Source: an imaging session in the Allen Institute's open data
# Strong gratings quiet most interneurons in visual cortex, and set the tempo of a rhythm they share

A strong visual stimulus might be expected to recruit the inhibitory cells of the visual cortex. In this quietly sitting mouse it mostly did the reverse. Fast, high-contrast gratings lowered the activity of 84% of the interneurons recorded in a column of primary visual cortex, and raised it in only a small, deep group.

On some trials gratings also threw nearly all of these cells into a common beat of four to six cycles per second. The beat did not copy the stimulus, yet the stimulus set its pace. It quickened as contrast rose, quickened further as the bars moved faster, and dropped back when they moved fastest.

## The cells and the experiment

Cortical interneurons release GABA and come in several families. Parvalbumin cells inhibit the cell bodies of excitatory neurons, and somatostatin cells inhibit their dendrites. VIP cells mainly inhibit other interneurons, and neurogliaform cells supply slow inhibition near the surface. Here all families could carry the calcium indicator jGCaMP8s, so they were seen together but cannot be told apart. Excitatory cells were not recorded.

The recording followed 563 interneurons in an adult male mouse for about an hour. They lay in eight planes, each 400 µm wide, from 40 to 320 µm deep, which spans layer 1 to roughly the top of layer 4. The mouse had no task. It ran for about 4% of the time, and only slowly, at around 4 cm per second.

Gratings drifted in eight directions, for two seconds each, with one second of grey between them. Two blocks varied contrast from 5 to 80% at a drift rate of 1 Hz, meaning one light and dark cycle per second. Two others varied drift rate from 1 to 15 Hz at 80% contrast. Six minutes of grey divided the session, and 27 blank trials were scattered among the 1,093 gratings. The logged stimulus times were 20 seconds early and have been shifted to match. The identity of each grating was inferred from its code number and checked against the responses, though the two fastest rates and the labels horizontal and vertical rest on the order of the codes.

Responses below are percentages of a cell's baseline fluorescence, with the mouse still unless stated. Neuropil means the mesh of labelled axons and dendrites around the cell bodies. Its light contaminates them, and most of it has been subtracted unless stated.

## Gratings ignite a rhythm across the column

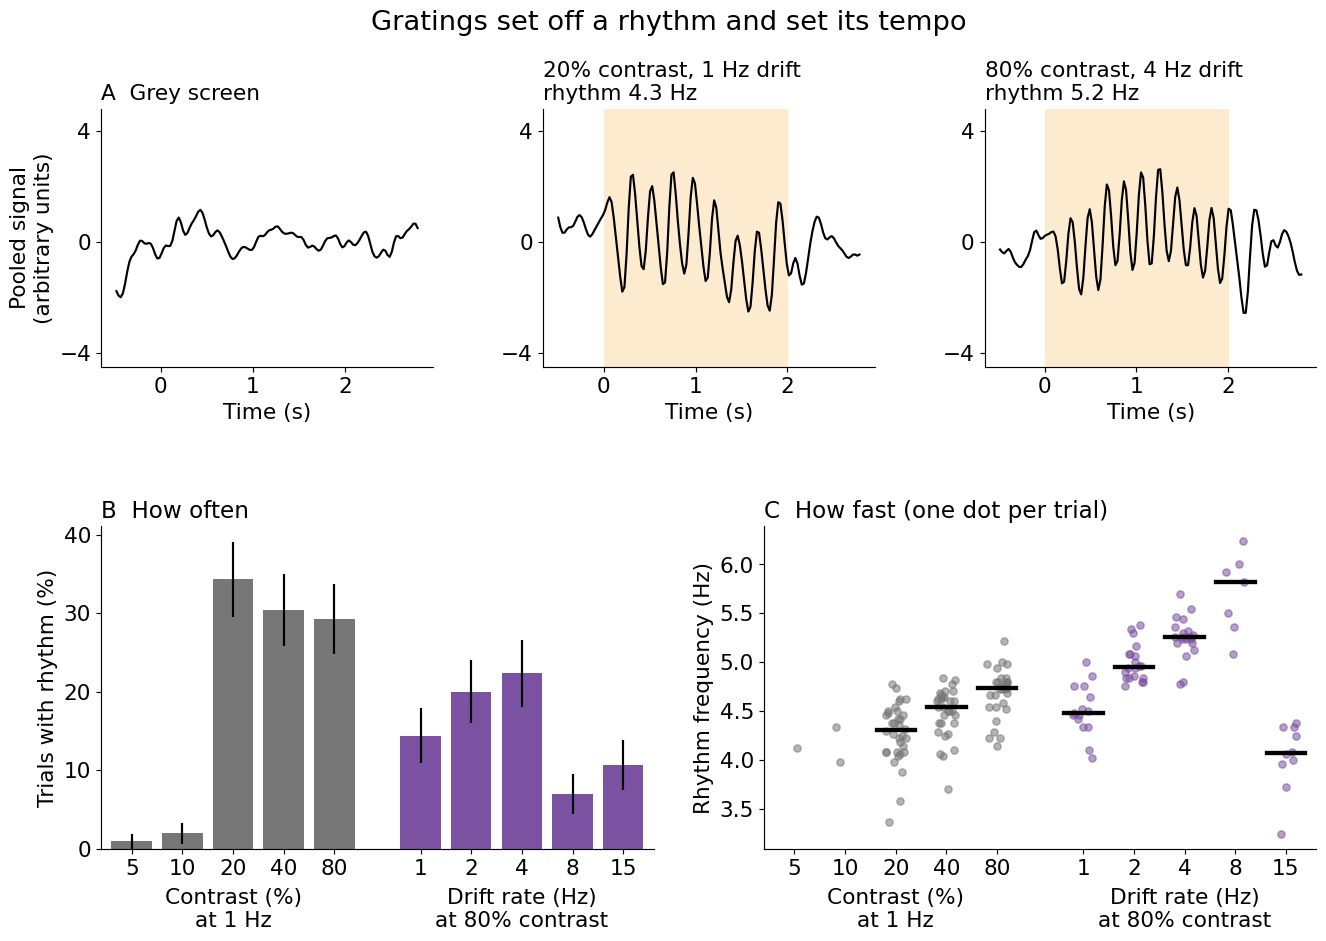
The traces in panel A show inhibitory neuropil pooled over the four deeper planes, with the grating period shaded. Because the planes were scanned in turn, together they resolve faster events than any one of them could. The network broke into 178 bouts of oscillation, with a median length of 1.3 seconds and a median frequency of 4.6 Hz.

Almost every interneuron took part. The rhythm was detectable in 96% of cell bodies, and in 76% after the whole surrounding neuropil signal was subtracted. Of the participating cells, 99% peaked within a quarter of a cycle of the population. The column beat nearly as one: all eight planes peaked within about 15 ms of each other, less than the time taken to scan one.

Ignition had a threshold. Gratings of 5 or 10% contrast set off the rhythm on 3 of 205 trials. Gratings of 20 to 80% did so on 96 of 307, and 80% was no more effective than 20%. Orientation mattered too. In the contrast blocks, horizontal bars of at least 20% contrast ignited it on 49% of trials and vertical bars on 17%. In the drift-rate blocks the figures were 19% and 2%. Context also counted, since the same 80%, 1 Hz grating ignited it on 29% of trials in the contrast blocks but 14% in the drift-rate blocks (panel B).

The rhythm filled 7% of the time the mouse sat still during the grating blocks. It never appeared in the six minutes of grey or in 139 seconds of running, so a shaking brain is a poor explanation. It also stayed away after the mouse had stopped. In the 30 seconds after a run, gratings of at least 20% contrast ignited it on only 4 of 85 trials, against 22% at other times. Lingering arousal probably holds it off. For a given grating, it was about half as likely when the running-sensitive cells had just been at their most active.

Other work describes visually evoked oscillations of 3 to 5 Hz in the membrane potential of mouse visual cortex neurons, though at high and low arousal alike (Einstein and colleagues, 2017). Rhythms in this range have been tied to the loop between thalamus and cortex (Nestvogel and McCormick, 2022). This is probably the same event, seen from the inhibitory side. Days of familiarity with a stimulus promote such oscillations (Gao, Lim and Chubykin, 2021), which a single hour cannot test. Here the largest change followed behaviour. The rhythm occupied 11% of the first contrast block and 11% of the start of the second, then fell to 2% once a series of runs began.

## The stimulus sets the tempo

The rhythm's frequency climbed with contrast, from a median of 4.3 Hz at 20% to 4.5 Hz at 40% and 4.7 Hz at 80% (panel C). It climbed more steeply with drift rate. Gratings drifting at 1, 2, 4 and 8 Hz produced rhythms of 4.5, 5.0, 5.3 and 5.8 Hz. Over those 63 trials the rank correlation between drift rate and rhythm was 0.82, and it held separately in two blocks about half an hour apart. Cell bodies with the neuropil removed gave the same frequencies to within 0.1 Hz.

The network was not following the bars. A 4 Hz grating, close to the rhythm's natural pace, pushed it away to 5.3 Hz instead of capturing it. At a drift rate of 15 Hz the trend reversed and the rhythm slowed to 4.1 Hz. The two fastest conditions rest on only seven and ten oscillating trials, so their values are the least certain.

This suggests an oscillator with its own period, which steady input can shorten. One guess is that more retinal drive brings thalamic cells to their next burst sooner after each wave of inhibition, and that 15 Hz is too fast to supply much drive. One result sits badly with that guess: the cortical cells best driven by gratings responded as strongly at 15 Hz as at 4 Hz. The tempo therefore does not simply track their activity.

## Fast gratings suppress most interneurons

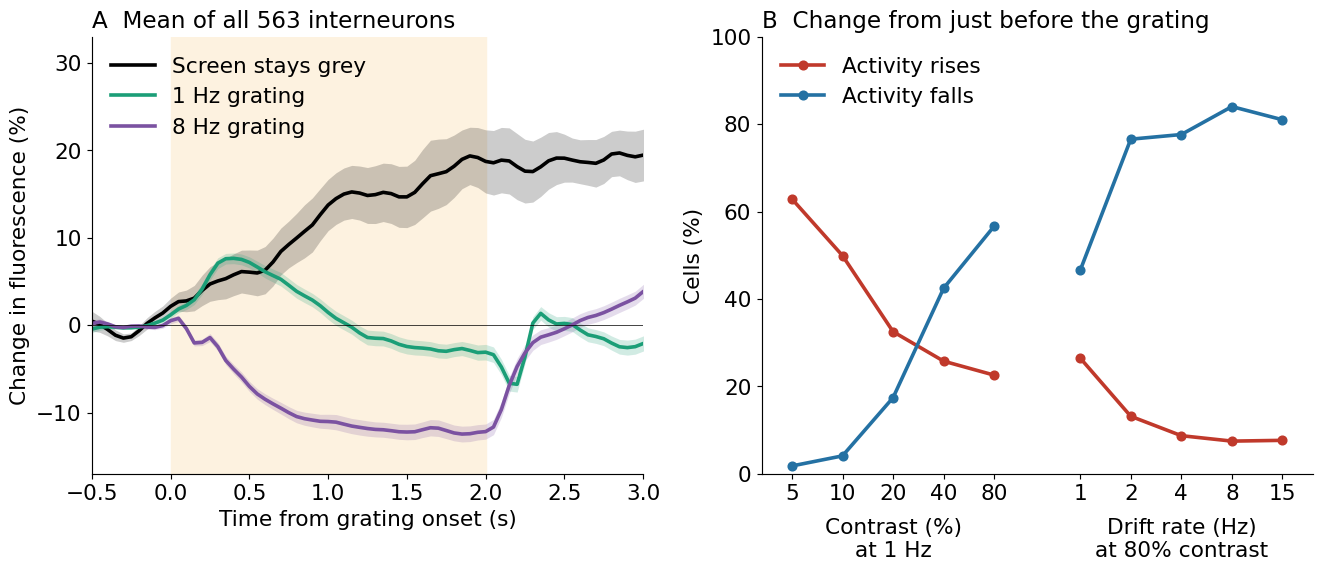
A grating drifting at 8 Hz lowered activity in 473 of the 563 cells and raised it in 42, compared with the half second before it. The suppressed share was 47% at 1 Hz and already 77% at 2 Hz. Suppression was nearly universal near the surface, reaching 96% of cells in the upper 160 µm against 63% in the two deepest planes.

Blank trials show that this understates the effect. When a grating failed to arrive, mean fluorescence rose by 14%, whereas an 8 Hz grating lowered it by 11% (panel A, where bands show standard errors). One second of grey was too short for the cells to recover, so the apparent baseline was itself a suppressed state. When the long grey period began, mean activity above baseline jumped from 16% to 37%, and three quarters of the cells became more active. It then sagged to 26% over six minutes, about the level of the mixed-contrast block that followed.

The suppression does not depend on the rhythm, since 85% of cells showed it on trials without one. It remained in 75% after full neuropil subtraction, and in 79% of the cells that stayed best in focus. It was about as large on the 16 fast-grating trials during which the mouse ran.

VIP cells are known to be suppressed by high-contrast gratings (Millman and colleagues, 2020). But a survey of molecularly identified interneurons, using brief gratings of limited size, found most families predominantly excited (Bugeon and colleagues, 2022). The suppressed share here is too large to be VIP cells alone. A plausible mechanism is that long, strong gratings reduce the local excitation on which most interneurons depend. Mouse cortex behaves as an inhibition-stabilized network, in which extra drive to inhibitory cells can paradoxically lower inhibitory firing (Sanzeni and colleagues, 2020). Whether excitatory cells fell silent here is unknown.

## Faint gratings mostly let the cells recover

At 5% contrast, 63% of cells increased their activity and only 2% decreased it (panel B). The balance tipped between 20 and 40% contrast, and at 80% the shares were 23% and 57%. At first sight, most interneurons prefer faint stimuli.

The blank trials argue otherwise. The population rose by 5.2% during the faintest grating, and by 6.4% when nothing was shown in the same blocks. Fewer than one cell in ten responded significantly more to that grating than to a blank, although with just 12 usable blanks small effects would be missed. Most of the rise is probably recovery from earlier gratings.

The circuit did still see the faint grating. The pattern across cells identified its direction on 40% of held-out trials, where chance is 12.5%, compared with 68% at the highest contrast. A weak stimulus thus rearranges inhibitory activity while barely changing its total. The tipping point lies near the contrast that ignites the rhythm, and near the 20% at which Millman and colleagues saw somatostatin cells take over from VIP cells. A common cause is possible but untested.

## A small deep group rises first and stays on

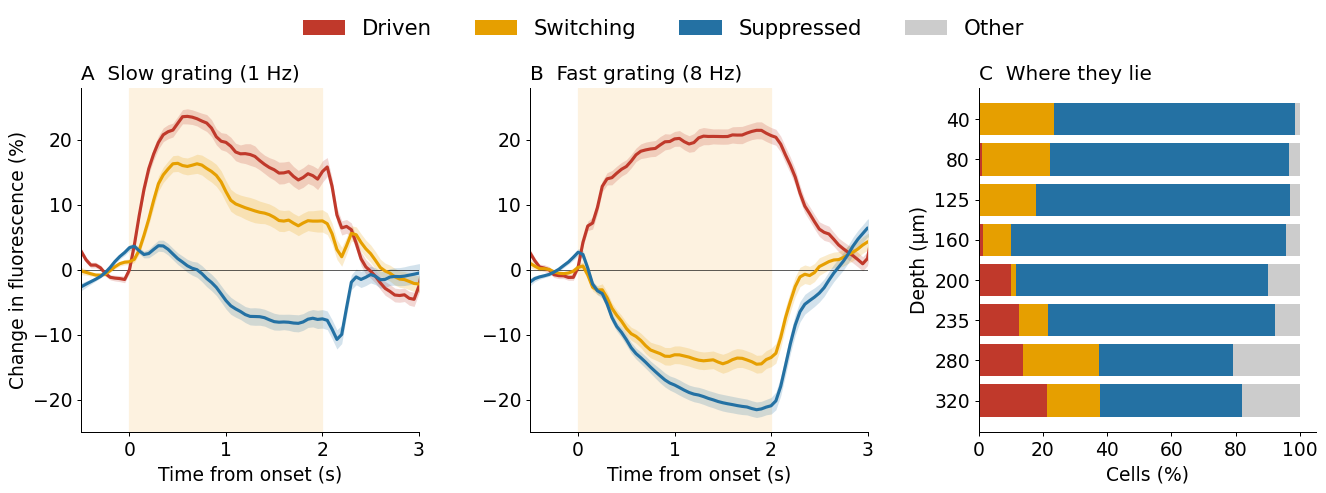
Drift rate sorted the cells into three kinds of response, which grade into one another. The traces show cells sorted on the first drift-rate block and measured on the second, while the counts use both blocks.

The 42 driven cells were those excited at 8 Hz. Because the neuropil around them dimmed, only 18 showed this with none of its light removed. They rose by 20 to 25% at every drift rate, and their response grew about fivefold from the lowest contrast to the highest. Forty of them lay at 200 µm or deeper, and they made up 21% of the deepest plane. Only four were more active on the long grey screen than during the preceding gratings. They also cared little about locomotion: running excited 33% of them, against 83% of other cells at the same depths.

The 86 switching cells reversed sign. They rose by about 12% at 1 Hz, did not change on average at 2 Hz, and fell by 11% at 8 Hz. Their excitation was brief. Around half a second into a slow grating they were up 17%, against under 4% on blank trials, but in its last second they were no higher than on blanks. The reversal was reliable, since 92% of the cells that switched in the first block did so again in the second. They formed about a fifth of the cells in the top two planes and in the bottom two, but were nearly absent at 200 µm. A further 387 cells were suppressed by fast gratings without being excited by slow ones.

The groups moved in order. With slow gratings, driven cells reached half their peak in a median of 0.15 seconds and switching cells in about 0.21 seconds. With fast gratings, driven cells took 0.24 seconds, and suppression reached half its depth at 0.49 seconds. Calcium signals fall more slowly than they rise, so the true delay of suppression is probably shorter.

The driven cells resemble somatostatin cells in their liking for high contrast, though their speed and depth would also suit parvalbumin cells fed by the thalamus. It is tempting to make them the source of everyone else's suppression. Single trials cannot test this, because the correlation between the two groups swung from +0.6 to −0.5 with the amount of neuropil light removed. But the driven cells' response hardly changed between 1 and 8 Hz, while the suppressed group's fall deepened from 6% to 17%. A loss of excitation to the other cells at high drift rates seems at least as likely.

## On a grey screen, two sets of cells take turns

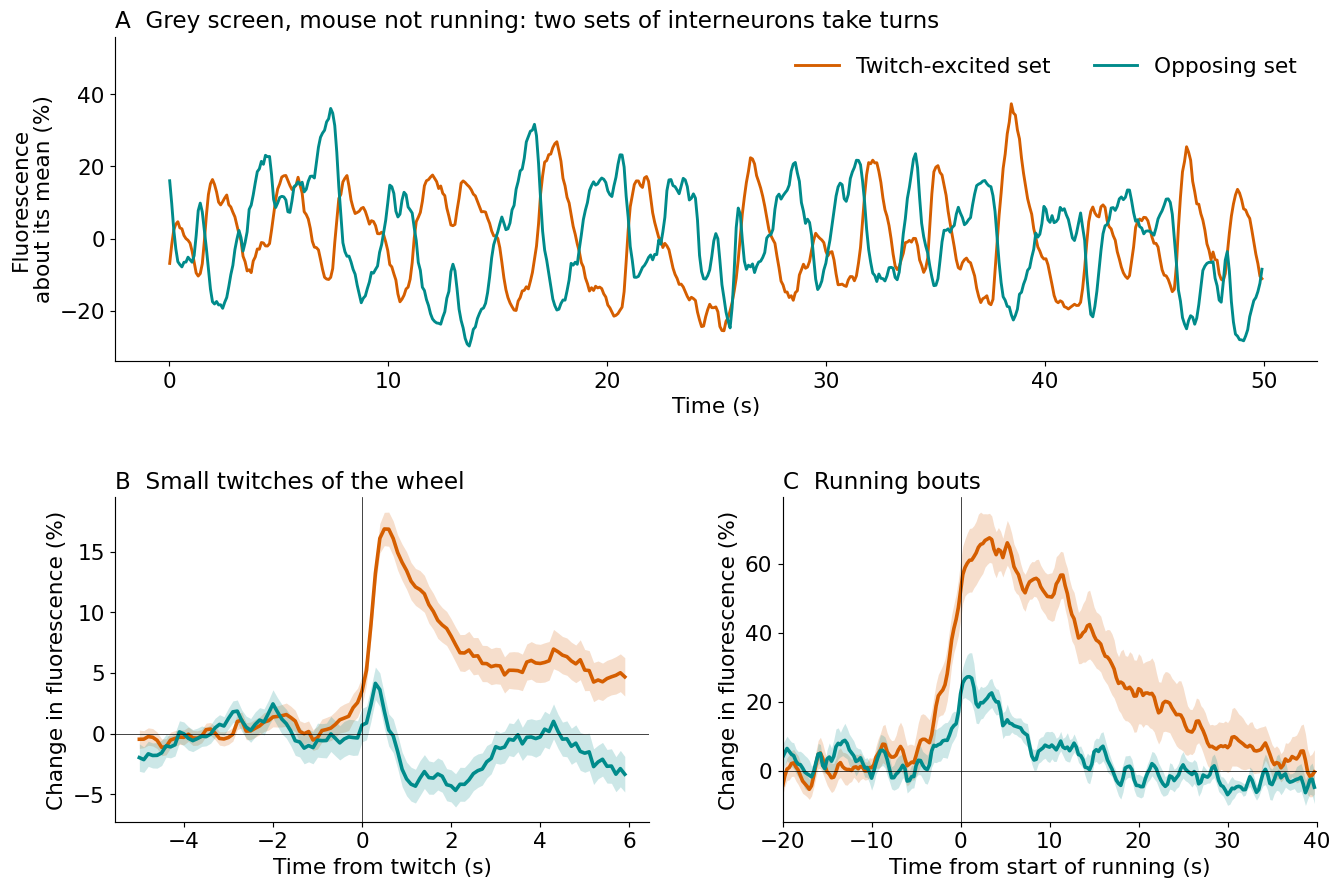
Without gratings, the fast rhythm gave way to a slow alternation. Two intermingled sets of interneurons traded activity with no fixed period, typically completing a swing in three to four seconds. The figure shows the 57 cells at each extreme of this tendency, and panel A comes from the stretch of grey used to pick them.

A cell's allegiance was stable between the two halves of the grey period (correlation 0.92). Sets chosen in the first half had a correlation of −0.34 in the second, whereas random sets of the same size moved together at +0.93. The opposition rides on a shared signal, and it appears only once neuropil light is removed. During gratings the same two sets rose and fell together, at about +0.5.

Movement identified the two sides. After 111 tiny twitches of the wheel during the grating blocks, one set rose by 11% and the other fell by 3% (panel B). The 14 twitches on the grey screen split them further, with a rise of 22% and a fall of 17%. Vertical movement of the brain could mimic this by bringing some cells into focus and others out. However, a cell's allegiance was only weakly related to whether it brightened or dimmed as the focus slowly drifted.

Running, which occurred only during the grating blocks, raised both sets, by 59% and 13% (panel C). Across 11 bouts it excited 80% of all interneurons, or 56% after full neuropil subtraction, and suppressed very few. Its effect was more than twice as large at 125 to 200 µm as in the two deepest planes.

Bugeon and colleagues found that interneuron subtypes lie along an axis, from those most active in alert states to those most active at rest. The seesaw probably reflects small swings of arousal acting on that axis, with running adding a general excitation on top. This remains a guess, because no pupil or face measurements were available.

## Orientation preference changes across the column, more than down it

Responses to slow gratings of at least 20% contrast depended on direction in 56% of cells. Among these, cells in different planes but within 50 µm of each other sideways had faintly similar tuning, with a correlation of about 0.1 measured on separate trials, or 0.06 after full neuropil subtraction. Beyond 200 µm sideways it was near zero. Depth mattered much less: vertically aligned cells more than 150 µm apart still correlated at 0.09. Shared trial-to-trial fluctuations were almost uniform by comparison, falling only from 0.25 to 0.21 across a plane.

The tuning similarity reflected a gradient. In the third of the cells at one side of the field, 26% favoured vertical over horizontal bars. In the opposite third, about 260 µm away, 59% did. These figures come from the second half of the session, with the gradient's direction fixed from the first. The same trend appeared in all eight planes. It was more orderly in the neuropil than in the cell bodies, but they kept most of it after full subtraction, at 33% against 59%.

Excitatory cells in mouse visual cortex cluster weakly by tuning, over about 40 µm (Ringach and colleagues, 2016). The bias here is much broader. Interneurons that pool many neighbours could average away individual preferences and expose a faint regional bias. That bias might belong to the cortex, or it might arise from how the screen's geometry maps onto this patch. One field of view cannot decide.

## What this session adds up to

In this mouse, most superficial interneurons were more active with a blank screen or a moving body than with a strong grating. Fast gratings shifted inhibitory activity to a few deep cells. When the mouse was at rest, gratings above a contrast threshold sometimes started a column-wide rhythm whose pace depended on their contrast and speed.

These are observations from one animal that rarely ran. The focus drifted enough to change the brightness of 40% of cells, net of neuropil, more than twofold over the hour, so the findings lean on comparisons across seconds and on repetition between blocks. The cell identities and the thalamic origin of the rhythm are inferences from other work.

